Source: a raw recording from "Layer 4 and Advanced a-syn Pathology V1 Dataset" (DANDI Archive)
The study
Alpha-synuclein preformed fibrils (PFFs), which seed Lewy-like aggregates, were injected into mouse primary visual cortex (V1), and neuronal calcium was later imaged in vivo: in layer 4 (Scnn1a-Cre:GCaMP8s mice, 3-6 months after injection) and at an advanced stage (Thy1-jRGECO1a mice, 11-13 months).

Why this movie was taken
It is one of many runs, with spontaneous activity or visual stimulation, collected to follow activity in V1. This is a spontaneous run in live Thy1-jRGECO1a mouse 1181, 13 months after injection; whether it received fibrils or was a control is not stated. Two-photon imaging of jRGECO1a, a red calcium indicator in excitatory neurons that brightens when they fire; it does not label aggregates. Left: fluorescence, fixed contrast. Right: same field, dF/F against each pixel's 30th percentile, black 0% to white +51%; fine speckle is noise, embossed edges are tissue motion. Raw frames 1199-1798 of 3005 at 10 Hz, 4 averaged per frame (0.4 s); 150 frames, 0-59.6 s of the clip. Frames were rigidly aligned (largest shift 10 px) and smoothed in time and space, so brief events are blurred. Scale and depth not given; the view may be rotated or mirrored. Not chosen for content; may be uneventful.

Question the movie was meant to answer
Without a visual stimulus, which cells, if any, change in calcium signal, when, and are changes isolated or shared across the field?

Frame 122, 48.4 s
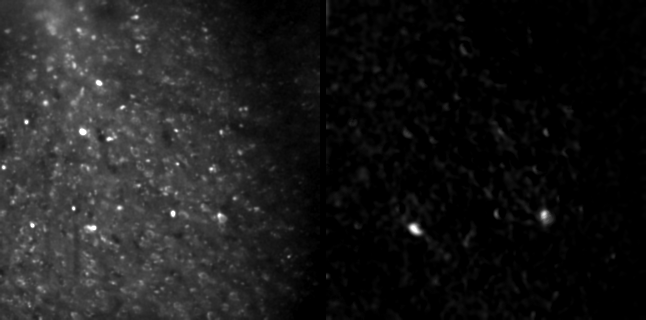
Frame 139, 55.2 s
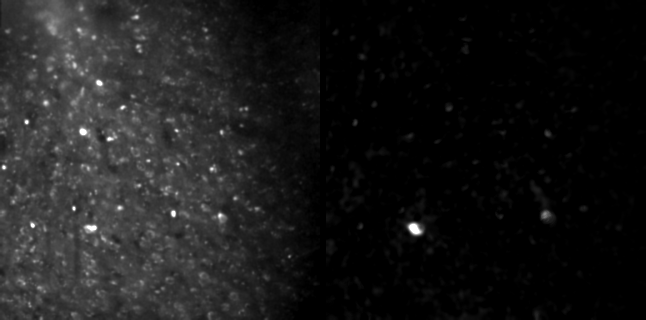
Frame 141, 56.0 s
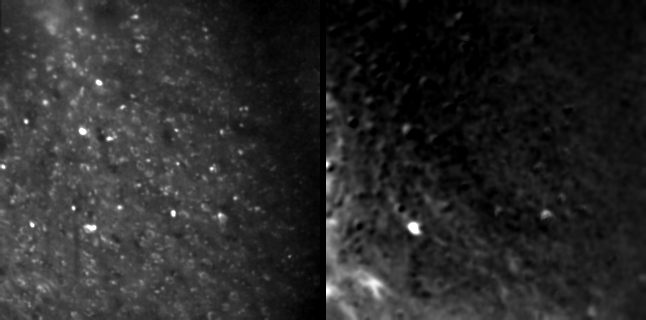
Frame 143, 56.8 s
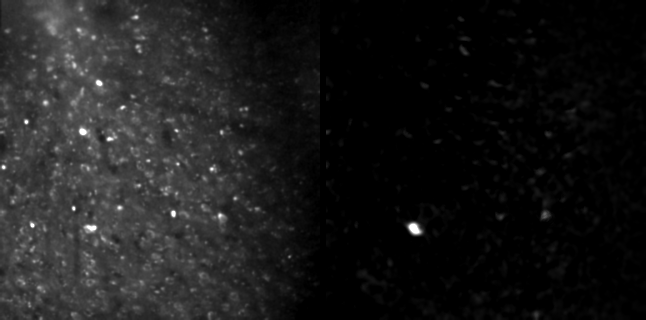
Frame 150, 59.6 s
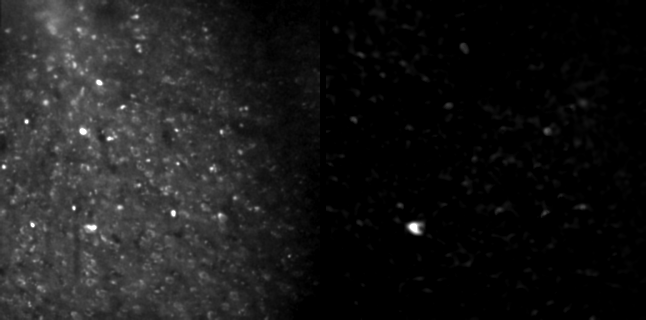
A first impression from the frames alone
A second neuron escalates from a weak crescent to short bursts and then a plateau lasting over 7 s. Frames: a faint crescent at 42.4 s, stronger at 44.0-45.6 s, weak at 47.6 s, strong at 48.4 s, weak at 49.2-50.8 s, then at the ceiling from about 52 s to the end. It falls quickly between bursts, so clearance was working, which makes recurring spikes the likeliest cause of the plateau. The tenth shared rise neither starts nor stops it. Inference: a single cell building from bursts to sustained activity amid quiet neighbours could reflect cell-specific hyperexcitability or ordinary preferred internal drive; treatment is unknown.

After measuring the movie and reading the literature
One neuron's calcium bursts, then stays high
In a resting 13-month mouse visual cortex recording, one neuron gave two brief calcium bursts and then stayed bright for at least 8 seconds until the clip ended; the bursts did not build up steadily, and whether the neuron kept firing or cleared calcium slowly cannot be told from this clip.

What cannot be tested comes first: the mouse's treatment is not stated, no control can be identified, this cell is in no other movie opened, and the 10 Hz trace was not available. Cause is therefore open.

The activity itself is real. The cell stays within -10 to +12% of baseline for 100 frames, rises to 90% at 44.8 s, falls to 15%, rises to 65% at 48.4 s, falls to 10%, and from 51.6 s stays at about 80-116% until the clip ends. The soma brightens in the left panel beside a body that is bright throughout. Bursts and plateau share a footprint (r=0.97 and 0.93), movement is at most about half a pixel and does not follow the signal, and an ROI unsaturated during the plateau shows the same sequence, although its baseline was offset by 14-21% beforehand.

The escalation story does not hold. The crescent at 42.4 s is 3%, inside baseline fluctuation, without the cell's shape. Burst 2 is smaller and shorter than burst 1, so only 1 of 3 events is long. The flat ceiling is partly display clipping. Eight seconds is a lower limit, because the excerpt stops.

Does the plateau mean recurring spikes? Both bursts fall with a time constant of about 1 s. If that held, calcium entry had to continue, most simply through firing. Against this, the plateau fits one smooth 26 s decay with no significant re-rise. That leaves slowed clearance as a serious rival, although one drop of 13 points in 1.2 s is faster than it predicts. Simulation shows that averaging and smoothing would erase bursts 0.8 s apart or closer, so the smoothness cannot decide. They can merge bursts but cannot create the sustained rise.

Long plateaus are not peculiar to this cell. A second neuron in the field stayed above 30% for 45 s and one cell in mouse 1229 held for 37 s, partly saturated. Two active cells in mouse 1161 had none over 8 s. So plateaus were found in 3 cells of 2 mice; the burst-burst-plateau order in 1 cell and 0 of 5 other movies.

Calcium events over 8 s are already scored in wild-type and Alzheimer-model cortical dendrites, and fibril-seeded mice show larger, more frequent cortical transients with normal kinetics. What remains new is one soma's sequence, seen once. This is best filed as a sustained calcium bout of undecided mechanism.

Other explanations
1. Slowed clearance, buffering failure or a cell becoming ill, about 20%. For: the plateau fits one 26 s decay; the first 17 s of the other plateau in the field fit 35 s, and the whole of it fits poorly (residual SD 20). Against: this cell cleared with a 1 s constant twice within 7 s of the plateau, and the 13-point drop is too fast for it. It would need clearance to change at the third event; not excluded.
2. Sustained depolarisation or calcium entry with few spikes, about 15%. For: plateau depolarisations drive strong calcium signals in culture. Against: those lasted hundreds of ms. Optically the same as the main explanation.
3. Motion, focus or the adjoining bright body, about 3%. Against: shifts, sharpness, footprints and an unsaturated ROI. The 34-38 s motion bout ended about 6 s before burst 1. For: the lower ROI was offset before the bursts.
4. A distinct progressive escalation, about 2%. Against: the second burst is smaller and shorter; three events cannot establish a trend.
Fibril-driven hyperexcitability is a possible cause, not a rival trace; untestable here because treatment and inclusions are unknown.

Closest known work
Nearest: PMC5686812 (opened in part), motor cortex of wild-type and APP/PS1 mice, scores dendritic calcium transients over 8 s in both, with a larger share of apical dendrites affected in APP/PS1 during running. Same: calcium events over 8 s in cortical neurons, including wild type. Differs: dendrites, running, amyloid. Left as new: only this burst-burst-plateau order in one V1 soma.
PMC8643497 (opened in part): striatal fibril seeding gives more frequent and larger S1 transients at rest and on whisking in awake mice, kinetics unchanged. Same: fibril seeding, single-cell calcium. Differs: area, injection site, indicator, known controls; in the passages read, no plateau.
PMC11452489 (opened in part): plateau depolarisations give strong calcium signals in cultured neurons; hundreds of ms.
PMC7459331 (opened in part): prolonged burst firing in about 5% of layer 2/3 auditory cortex neurons, evoked by trained sound.
PMC4846379 and PMC6181368, opened in part: jRGECO1a lysosomal accumulation, bright with reduced response; a possible, untested identity of the steady body. PMC6181368 gives half-decay 110-180 ms in Thy1 lines.

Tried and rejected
Motion and bright-body explanation: rejected. Frame-107 crescent as first activity: rejected. Steady lengthening: rejected. Recurring bursts visible inside the plateau: looked for, not found, but averaging could hide them. The wobble first read as ongoing firing (101 to 110%) shrank to a rise of at most 3.8 points after re-registration and is not used. The first registration failed on a software argument and was redone. Automated event counts include slow motion-related traces and are not used as cell counts. The cell could not be followed past raw frame 1798.

